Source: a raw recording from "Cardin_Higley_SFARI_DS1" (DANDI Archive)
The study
MeCP2 regulates gene expression; its loss causes Rett syndrome and its excess causes MECP2 duplication syndrome. The authors used widefield calcium imaging of the neocortex in awake, head-fixed mice to compare large-scale activity in control, MeCP2 knock-down and MeCP2 overexpression animals.

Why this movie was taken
It is one recording of many, from a control female (mouse 107), not chosen for its content. No stimulus is listed. Dorsal neocortex, both hemispheres from above, possibly rotated or mirrored. Left: GCaMP fluorescence (470 nm excitation), pooling many cells per pixel, blood-flow corrected by the authors. Right: change from each pixel's clip mean, -4.2% (black) to +3.8% (white), smoothed, with dim and noisy pixels damped. Changes along the midline and rear veins are likely residual blood signal; mottling is noise. The clip is 200 frames, 0.3 s apart (three raw frames averaged), 0 to 59.7 s; spatially subsampled and enlarged; no motion or bleaching correction added. Scale not recorded. Wheel speed (2 s means) is mostly 9-31 cm/s, falling to 2 at 6-8 s and 0 at 28-32 s; face movement is lower (25-35 on a 0-100 scale) at 6-10 s and 28-32 s.

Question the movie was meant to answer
How does activity across the dorsal cortex vary over time and between regions, and does any change accompany running or face movement?

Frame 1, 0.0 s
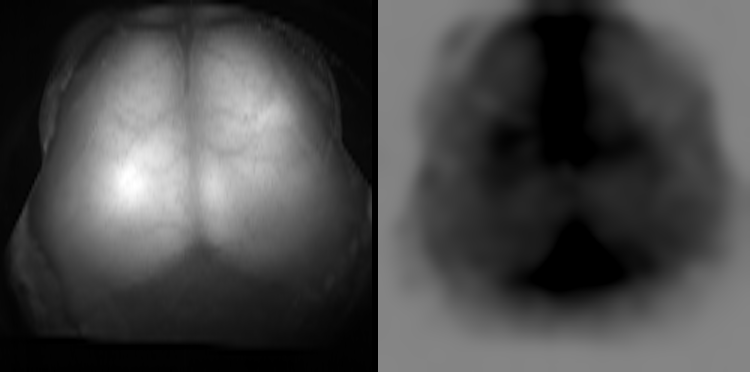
The dorsal neocortex of an awake, head-fixed mouse lies under view, its two hemispheres separated by the midline sinus and diverging at the back, where the large rear veins run. When cortical neurons fire, calcium enters through voltage-gated channels and GCaMP brightens; each pixel pools many cell bodies, dendrites and axons, so it reports the summed activity of a patch of cortex, smoothed by the sensor's slow decay. In other mouse work, thalamic input, callosal and long-range cortical connections, and cholinergic and noradrenergic arousal signals coordinate these patches, often symmetrically, and running or facial movement raises activity broadly. This control animal shows how such patterns vary without altered MeCP2. The steady brightness of the left map, strongest in one posterior-medial patch, mainly reflects indicator expression, illumination and optics rather than firing.

At the start, nearly the whole cortex sits below its average for the minute, by almost 3%, with lower paired patches beside the midline at mid-length in both hemispheres. This suggests a widespread, roughly bilateral low in activity. Wheel speed averages 15 cm/s over the first 2 s, but that average cannot say whether the mouse is already running at this moment or still standing. The deepest decreases follow the midline and rear veins and are likely residual blood signal, which may also contribute to the cortical dimming nearby.

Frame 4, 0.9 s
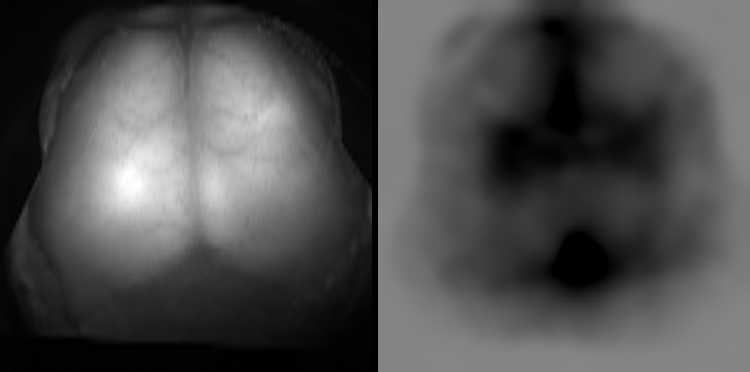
Cortical activity is separating by region: frontal and lateral cortex in both hemispheres climb back toward their minute averages, while the paired patches at mid-length sink further. These patches deepen and spread within the first 0.3-0.6 s, then begin to ease beside the midline by 0.9 s, although they remain lower than at the start farther out. Their position suggests limb and trunk somatosensory cortex with adjoining motor cortex, but no area map confirms this.

The near-mirror timing fits shared thalamic or callosal drive, with neurons there probably firing less and calcium being cleared, while input recovers elsewhere. A uniform rise in arousal would not by itself explain these opposite changes, and the 2 s wheel averages cannot tie them to particular strides.

The deficit along the midline and rear veins shrinks over the same interval, so a fading blood signal may account for part of the recovery, especially medially.

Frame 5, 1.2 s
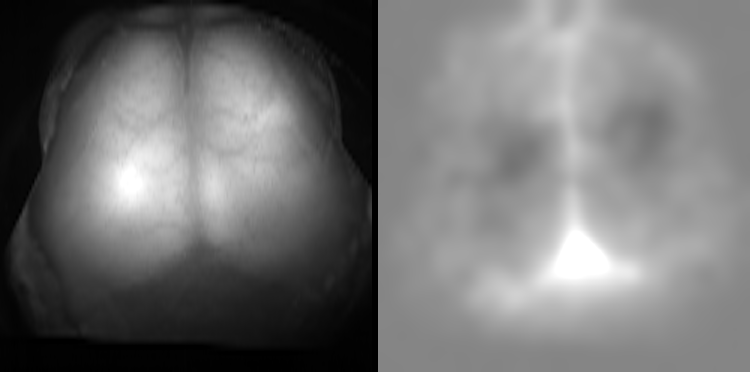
Nearly the whole dorsal cortex rises from below its minute average to at or slightly above it within 0.3 s, by about 3%, but this probably mixes neuronal activity with a large vascular signal. The sinus and rear veins contain no neurons, yet they swing furthest, from the deepest decrease to the strongest increase. In other awake mice, starting to walk quickly empties blood from the large midline draining veins and the dural veins, before blood volume rises in active cortex (PMC11931294); less blood absorbs less light, so the veins would brighten as here. The brain shows no measurable sideways movement at this step, which leaves blood volume, venous pressure or movement in depth.

The paired mid-length patches rise too but stay lowest in both hemispheres. Their persistence against the reversed vascular signal makes a regional lag in firing more plausible there, perhaps from weaker thalamic or cortical drive.

The 2 s wheel average of 15 cm/s would fit a mouse that stood for the first second and then set off, so the earlier low and this jump may be a rest-to-running change. Because cortex and veins reverse together, the neuronal share of that low remains uncertain.

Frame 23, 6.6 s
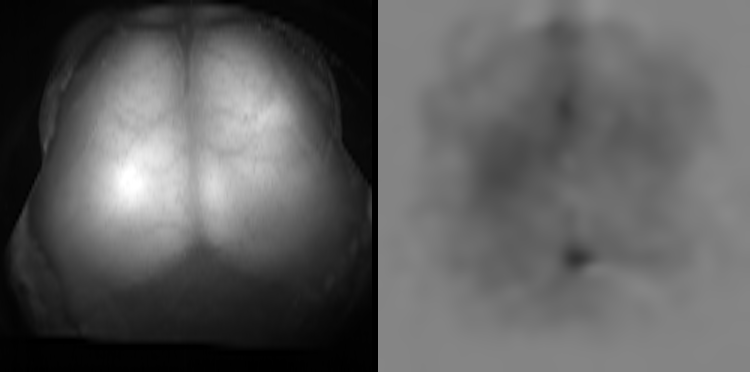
The cortex falls into a broad, bilateral low as the mouse nearly stops, with wheel speed averaging 2 cm/s over 6-8 s and face movement also reduced. Lower arousal drive and less movement-related input would reduce firing and let GCaMP's calcium signal decay. A mild fall appears in lateral mid-length cortex at 5.1-5.4 s while the rear veins are still bright, an opposite sign that favours reduced firing. The low is widespread by 6.6 s, deepest in one hemisphere's mid-length patch and weaker in its partner. One pause cannot establish the link, although the similar low at the start may also have been a stand before running.

These paired patches had recovered by 2.1 s. At 3.6 s a focus in frontolateral cortex, opposite the brightest resting patch, stands about 1.5% above the rest with the rear veins near average, so local sensorimotor firing is likely. By 3.9 s both mid-length patches are high too, but the veins surge at the same moment and part of that rise is probably vascular. At 6.6 s venous decreases are more confined, making the cortical low somewhat more credible as neuronal.

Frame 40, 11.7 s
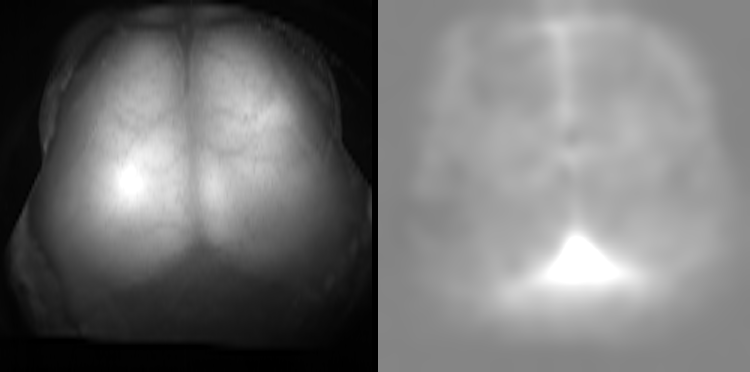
The cortex comes out of its low in stages, and the paired mid-length patches change on a different schedule from the veins. The patch that lagged at 6.6 s matches its partner by 7.2-7.5 s, both nearly 3% below average while the rear veins are moderately low. By 8.1 s the patches are back within about 1% of average even as the veins fall further, and by 9.0 s they are about 3% low again. This mismatch favours a real, bilaterally shared drop in firing, probably through thalamic or callosal input to sensorimotor cortex.

Between 9.0 and 9.6 s the cortex rises from about 1.6% below average to slightly above it, and the veins jump with it in the last step. The 8-10 s wheel average of 9 cm/s would fit a mouse that restarts late in that window, so running may drive this recovery; face movement recovers in the 10-12 s average, and these coarse averages cannot order the two. By 9.9 s the rise is clearest medially. At 10.5-10.8 s one lateral patch rises without its partner, so drive can also be one-sided. The large venous surge at 11.7 s is probably vascular, and the cortical rise beside it is modest.

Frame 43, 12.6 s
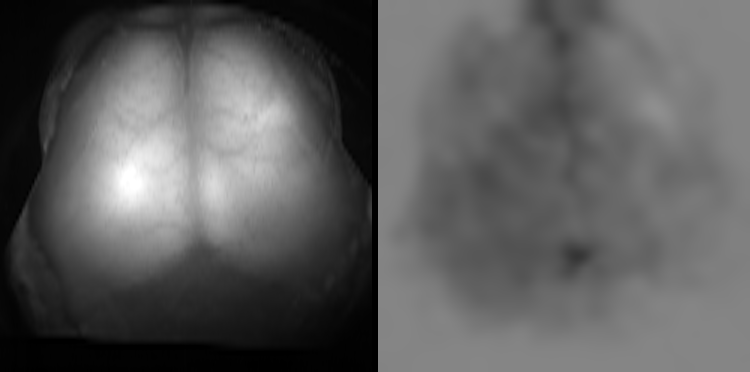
Activity across the dorsal cortex probably declines again, but unevenly and without a pause: wheel speed averages 18 cm/s and face movement is unchanged. Unlike the low at 6-9 s, this one barely singles out the paired mid-length patches, which fall about 0.4% further than the rest of cortex instead of more than 1%. It therefore looks like a different, more general decrease and says little against the link between those patches and the pause. The venous surge largely collapses by 12.0 s while the cortex stays near or slightly above average. The low then starts in posterior-lateral cortex of the hemisphere holding the brightest resting patch, and by 12.6 s covers much of both hemispheres, remaining deeper on that side. Such a staged fall suits waning recurrent and thalamocortical drive, with GCaMP's calcium decaying over several hundred milliseconds.

Frontolateral cortex of the other hemisphere stays near average, at the site of the 3.6 s focus, perhaps through local sensorimotor input. The brain shows no measurable sideways shift that would explain the difference between hemispheres. The midline decrease at 12.6 s is probably partly vascular.

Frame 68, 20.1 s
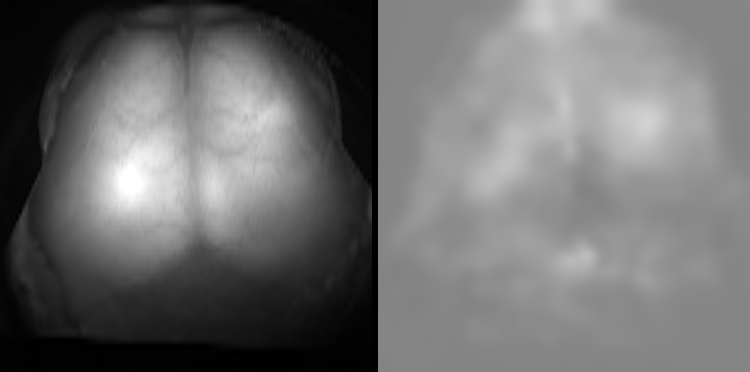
Neurons in frontolateral cortex, in the hemisphere opposite the brightest resting patch, probably become more active locally while the rest of the cortex follows another course. The area stands slightly above average at 18.9 s, when most of the cortex is low, at the same site as the 3.6 s focus. By 20.1 s it has strengthened and extends back toward the mid-length patch, as a weaker oblique band appears at mid-length in the other hemisphere. The two are not exact mirror images, so lateralised somatosensory or motor input, perhaps from a limb or the whiskers, fits better than uniform arousal. The brain does not shift sideways measurably here, and the broad, rounded form makes firing likely.

Before this, the cortex swings widely without a listed pause. It is high at 13.8 s, mildly low at 16.2 s and back slightly above average by 17.1 s; at 13.8 and 16.2 s the rear veins have the opposite sign, so simple venous spread cannot explain those states. Three deeper lows, at 14.7, 16.5 and 18.6 s, coincide with deep venous deficits, and those at 14.7 and 16.5 s are largely gone within 0.3 s. They are likelier pressure or blood-volume swings than silencing, and none singles out the paired patches. The posterior-medial rise at 17.7 s follows the midline and is probably partly vascular.

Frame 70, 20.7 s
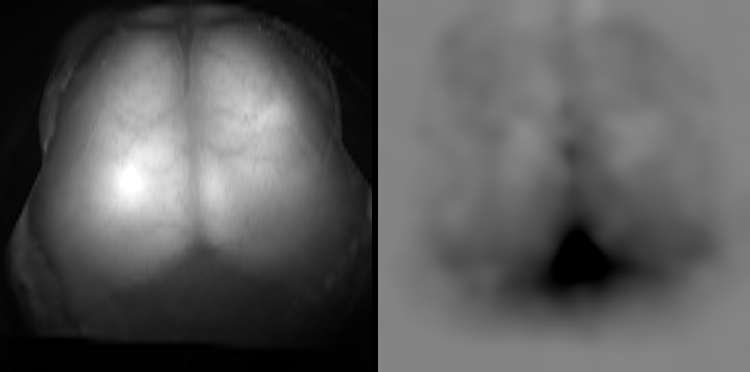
Firing in the frontolateral focus and in the oblique band of the opposite hemisphere probably subsides, while a much larger vascular or pressure-related change sweeps the rear of the brain. The venous junction drops from slightly above average to the bottom of the range within 0.3 s, then its deficit broadens along the rear veins and midline by 20.7 s. It contains no neurons, so this cannot be cortical silencing, and nearby posterior cortex, which dims on both sides, cannot be read cleanly.

The frontolateral focus also loses contrast with its own neighbours, which a uniform offset cannot explain; brief sensorimotor input ending and calcium being cleared would. What remains at 20.7 s is a weak, roughly mirrored pair of mid-length patches near average, with frontal cortex slightly lower. The earlier lateralised pattern has therefore become more bilateral, perhaps through shared thalamic or callosal drive. The mouse does not stop, but wheel speed eases from 23 to 16 cm/s and face movement falls from 60 to 39 between the 18-20 and 20-22 s averages. A brief easing of movement could therefore accompany both the venous drop and the fading focus.

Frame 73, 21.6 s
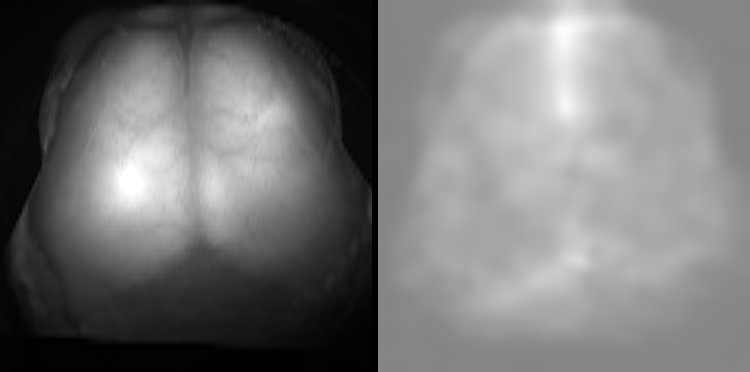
Nearly the whole dorsal cortex rises together, which fits a shared arousal or thalamocortical drive, but the timing suggests that much of the rise is vascular or movement-related. The cortex is still slightly low at 21.0 s, passes its minute average by 21.3 s and climbs further by 21.6 s. The neuron-free venous junction loses most of its deep deficit in that same first 0.3 s step, as at 1.2 s. The anterior midline brightens while the rear junction is still low, then becomes the strongest signal. The brain does not move sideways measurably, so blood volume or pressure changing unevenly along the sinus is likelier than a shift.

A small area over the brightest resting patch stands above its neighbours at 21.0 and 21.3 s, hinting at local firing, then merges into the general rise. The paired mid-length patches also lose their contrast by 21.6 s, and the frontolateral focus does not return. Broad depolarisation could produce this evenness, but so could a shared non-neuronal offset. Face movement recovers from 39 to 52 between the 20-22 and 22-24 s averages, so renewed movement could drive either.

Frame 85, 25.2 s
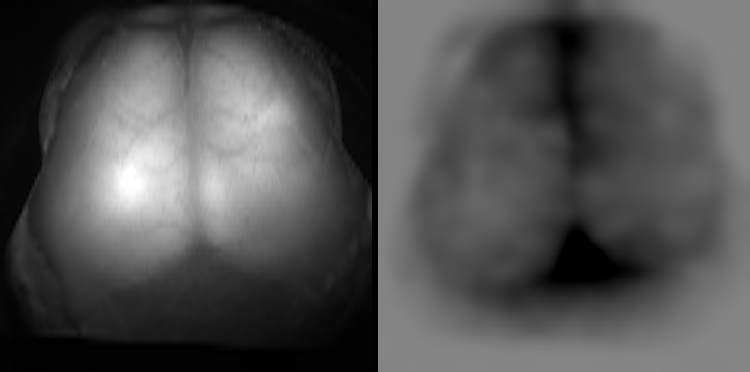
Cortical firing probably drifts down over this interval, while a separate vascular or pressure-related signal swings through the rear veins and dominates the final state. The cortex eases from its 21.6 s high and is slightly low almost everywhere by 23.4 s, although the venous junction remains above average. That opposite sign makes reduced recurrent or thalamocortical drive plausible. At 24.0 s the low is deeper frontally and in the hemisphere opposite the brightest resting patch, where a small frontolateral spot stays near average. At 24.3 s lateral cortex on the brightest patch's side rises to more than 1% above average while its counterpart is low, suggesting one-sided sensorimotor input; no sideways movement of the brain accompanies it.

The neuron-free junction peaks at 22.8, 23.7 and 24.6 s, then falls to the bottom of the range by 25.2 s with the midline. Such reversals are fast for ordinary dilation; venous pressure, breathing or pulse, possibly undersampled, is likelier. At 24.6 s rounded mid-length areas lag their brighter surroundings, as at 1.2 s, suggesting locally weaker firing. The uniform cortical drop at 25.2 s is less trustworthy. Wheel speed eases from 19 to 12 cm/s and face movement from 52 to 46 in the 24-26 s average, so slowing may contribute to it.

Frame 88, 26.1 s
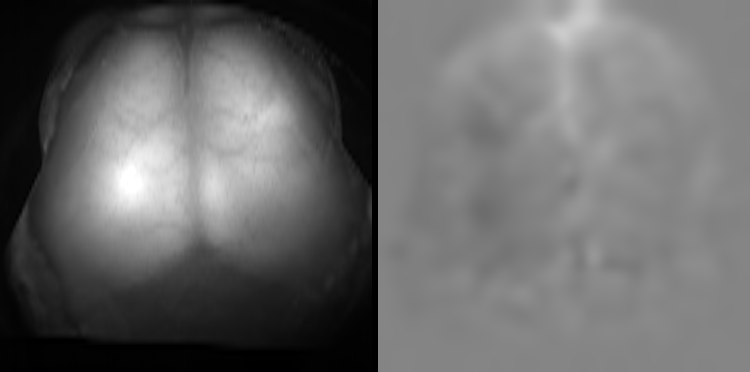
The cortex leaves its broad low together with the veins, so most of this rebound is probably vascular or movement-related rather than a surge of firing. Both deepen through 25.5 s, when cortex averages about 2% below its minute mean and the junction's deficit spreads along the rear veins. Frontal cortex and the anterior midline recover first at 25.8 s while the neuron-free junction stays very low; by 26.1 s nearly everything is close to its minute average. This repeats the front-to-back order seen before 21.6 s, favouring uneven blood volume or pressure along the sinus, since the brain shows no measurable sideways movement.

In the hemisphere with the brightest resting patch, lateral mid-length cortex was relatively spared at 25.2-25.5 s but lags by 25.8 s, and two weak lows remain at 26.1 s without clear partners. A uniform offset cannot reverse that asymmetry; reduced one-sided sensorimotor input is possible, though the difference is near the mottling. The mouse is slowing across these averages, from 19 through 12 to 9 cm/s, with less face movement, so the low fits falling movement but the rebound does not follow from it.

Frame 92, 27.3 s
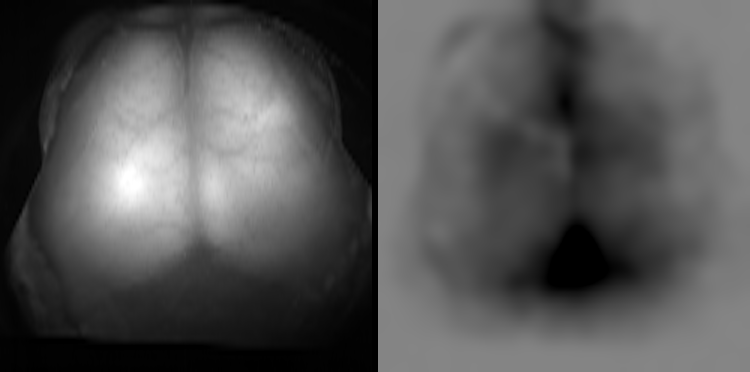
Cortical firing probably falls in paired mid-length patches as the mouse slows, beneath a larger vascular or pressure-related decline. The neuron-free venous junction drops first, reaching the bottom of the range by 26.4 s while most of the cortex stays near its minute average. The deficit spreads along the rear veins and anterior midline by 26.7 s, and the cortex then dims progressively. Unlike the earlier quick reversals, the junction's deficit persists for 0.9 s, so a sustained change in blood volume is plausible; large veins refilling as running wanes would absorb more light.

By 27.3 s a low patch stands out in each hemisphere, more than 2% below average, separated from the junction by less reduced cortex, so simple venous spread explains them poorly. Weaker shared thalamic or callosal drive to sensorimotor cortex fits better. Wheel speed is down to 9 cm/s and face movement to 34 in the 26-28 s average, so the patches fall as movement wanes, as they did near the first pause.

The one-sided lows at 26.1 s largely vanish by 26.4 s, so they were probably noise rather than reduced sensorimotor input.

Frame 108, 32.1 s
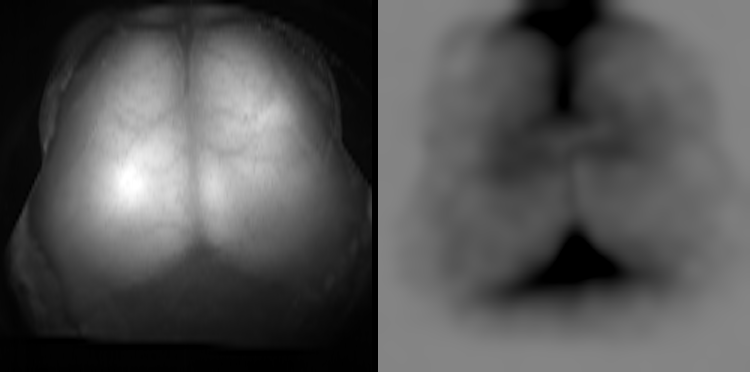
Neurons in the paired mid-length patches probably stay less active while the mouse stands still, with wheel speed at 0 and face movement low over 28-32 s. At 28.2 s frontal cortex is within 0.5% of its minute average, yet both patches are about 2% low. They are deepest, near 3% low, at 29.1-29.4 and again at 30.6 s, then ease at 31.2 s while the rear junction stays at the bottom of its range. That mismatch argues against simple venous spread. In other mice, the forelimb and hindlimb somatosensory areas carry the most information about whether the animal is running or resting (PMC10986998). If these patches are those areas, loss of stepping-related feedback and motor drive would fit; reduced arousal alone should affect cortex more evenly.

This strengthens the link with stopping for these patches. So far they have stood clearly below the rest of cortex only in the first 1.2 s, around the 6-8 s pause and from 27.3 s. The opening pattern closely resembles this one, so the mouse may have been standing then too.

The neuron-free rear junction stays low throughout, and the anterior midline deepens from 28.5 s. A sustained rise in venous blood volume during rest is likelier than neuronal silencing there, and may contribute to the general cortical dimming of 1-2%.

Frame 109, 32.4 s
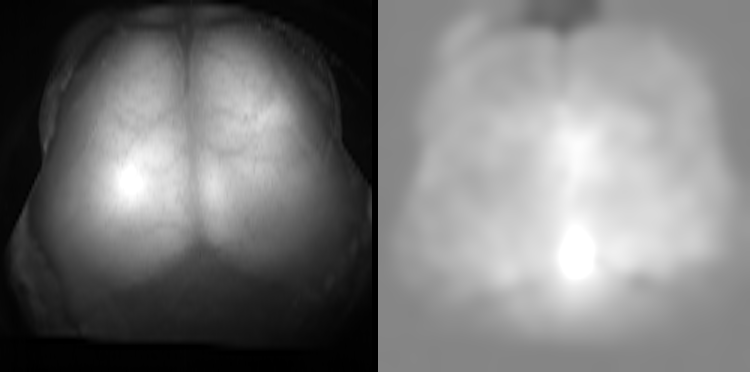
The cortex probably receives renewed arousal and sensorimotor drive as the stop ends, but a vascular jump makes up much of this rise. Nearly all of both hemispheres goes from about 1.5% below to 1.8% above the minute average in 0.3 s, just after the zero-speed period. In other mice, locomotion raises neural activity widely, while body movement changes intracranial pressure and large midline and dural veins rapidly lose blood as walking begins (PMC11931294). The neuron-free rear junction reverses from the bottom to the top of the range, as such emptying would make it do, and the brain shows no measurable sideways shift.

The paired mid-length patches lose their deficit relative to neighbouring cortex in both hemispheres. A uniform offset cannot do this, so returning limb or trunk input is plausible, though uneven blood volume could contribute.

The anterior end of the midline stays below average while the rear overshoots, so the front-to-back order noted earlier is not fixed.

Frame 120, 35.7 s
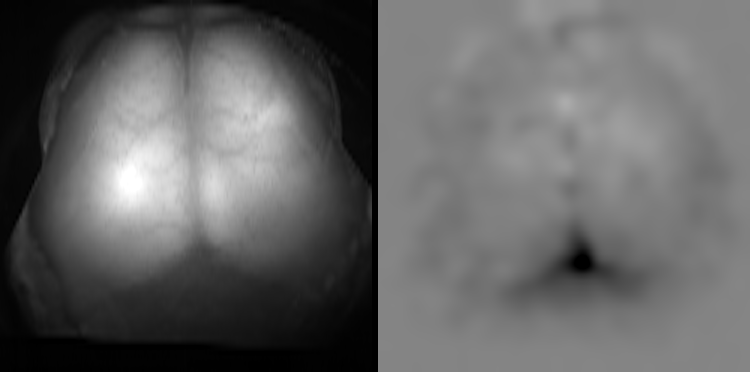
Neurons in mid-length cortex of both hemispheres probably fire more for about 3 s after the stop, as the mouse runs at 20 and then 29 cm/s. The general rise peaks at 32.7 s, about 2.6% above the minute average, with a broad patch in each hemisphere a further 1% higher. These patches stay raised by more than 1% at 33.6 s, when the neuron-free rear junction has gone low, then strengthen again between 34.2 and 35.1 s while the junction rises and falls. The patches' persistence through the venous dip makes renewed limb or trunk input and motor drive, suggested at 32.4 s, more convincing. They overlap the patches that were low during standing, so the same tissue has probably reversed sign.

At 34.8-35.1 s a compact focus just lateral to the brightest resting patch stands out without an equal partner, suggesting extra one-sided input. By 35.7 s it is gone and the patches are barely above average, consistent with input ending and calcium being cleared. The junction's repeated flips, ending at the bottom of the range, are likelier venous pressure or blood volume, which may exaggerate the cortical fall.

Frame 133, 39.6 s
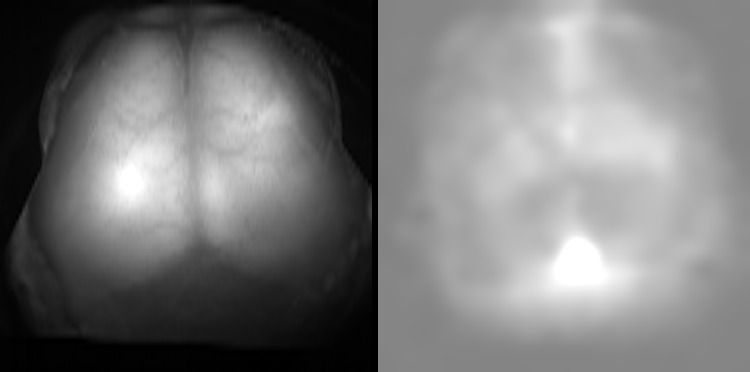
Neurons in lateral mid-length cortex of both hemispheres probably fire strongly in paired, unevenly timed bursts. At 37.8 s activity runs from frontomedial cortex along an oblique band, mainly in the hemisphere opposite the brightest resting patch, to a lateral focus about 3.7% above average, with a weaker partner of 2.4% across the midline. By 38.4 s this partner is the stronger, at 3.2% against 2.5%, and both drop sharply by 38.7 s. The neuron-free rear junction is at or only modestly above average at 37.8 and 38.4 s, making this some of the clearest evidence here for cortical firing. Callosal conduction takes only milliseconds, so a shift over about 0.6 s better fits changing limb or whisker input and motor drive on each side. The weaker partner's site matches the 35.1 s focus, which therefore probably belongs to a bilateral pair.

The preceding low at 36.3 s, deepest frontally, accompanies a large venous deficit and is less secure; by 36.6 s it is clearly deeper in the hemisphere with the brightest resting patch. Running slows from 29 to 11 cm/s between the 34-36 and 36-38 s averages, so the low may follow slowing, whereas the bursts occur at modest speed and unchanged face movement. By 39.6 s the junction surges and cortex rises more diffusely, probably partly from blood volume or pressure, though a band of stronger signal persists at mid-length.

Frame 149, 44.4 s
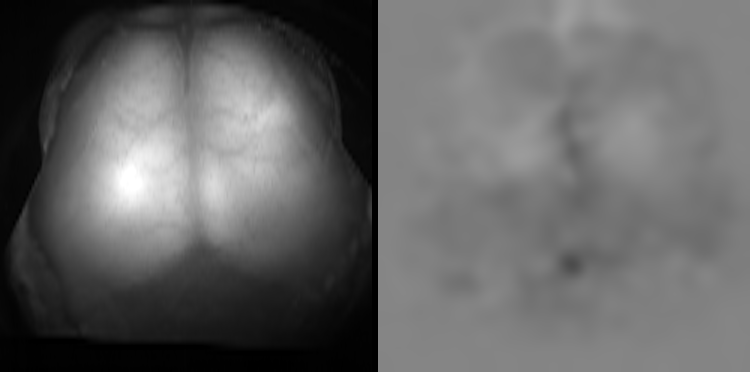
Neurons in frontomedial cortex and paired lateral mid-length patches probably stay active as the vascular surge subsides, and then one side fires more strongly. At 40.5 s the neuron-free rear junction is only slightly high, yet frontomedial cortex and both patches remain raised, so much of the pattern at 39.6 s was probably neuronal. At 41.1-41.4 s a compact focus appears just lateral to the brightest resting patch, at the 35.1 s site, about 2% above the rest of cortex with a weaker partner. Its return supports one-sided limb or whisker input added to shared drive. The junction surges at the same time, but a venous signal would not single out this spot, and the brain does not shift sideways measurably.

The focus is gone by 42.0 s, consistent with input ending and calcium being cleared. By 42.3-42.6 s the cortex is at or just below average, lowest in frontal cortex, while the junction is still high, so firing has probably dipped briefly. The area around the focus dips at 43.5 s with the junction high again, which venous spread explains poorly. By 44.4 s posterior cortex is mildly low, and a weak pair of more medial mid-length patches stands out; the thin midline deficit is probably vascular.

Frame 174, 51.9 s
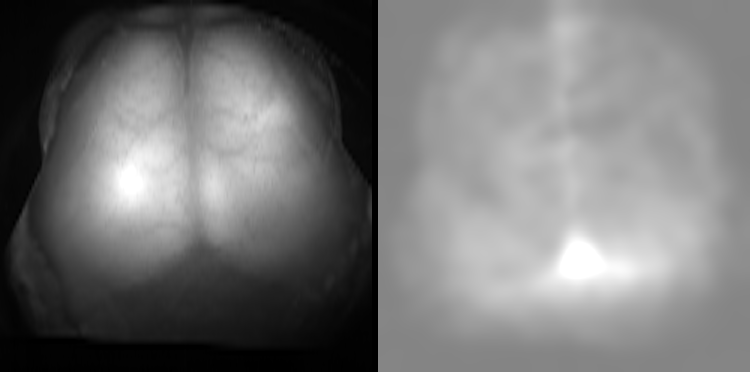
Neurons in the paired lateral mid-length patches probably fire a little less at 50.7-51.0 s, while vascular surges at 46.8, 49.8-50.4 and 51.9 s surround this local change. Both patches are low while the neuron-free rear junction is high, so venous spread explains them poorly; slightly reduced limb or trunk input and motor drive fits better. The dip is shallow, about 0.5% against 2-3% in the stop, and lies farther back. It comes while the mouse averages 31 cm/s, its fastest in the minute. Small dips therefore occur during running, but they do not match the deep, sharply paired low of standing.

Earlier, at 45.9 s, the hemisphere opposite the brightest resting patch sits below the other, with a lateral posterior rise on the brighter side and no sideways movement of the brain, suggesting briefly lateralised drive. At 48.0 s a rounded frontomedial area rises on the side of the brightest resting patch; extra premotor firing is possible, but the signal continues along the anterior midline, so vessels may contribute. A mild decline follows at 48.6-49.5 s, deeper in the opposite hemisphere, and is interrupted at 49.8 s.

The general rises peak at the junction and are mostly suspect as firing. At 51.9 s the patch lows have gone, so some recovery of cortical drive is possible beneath the surge.

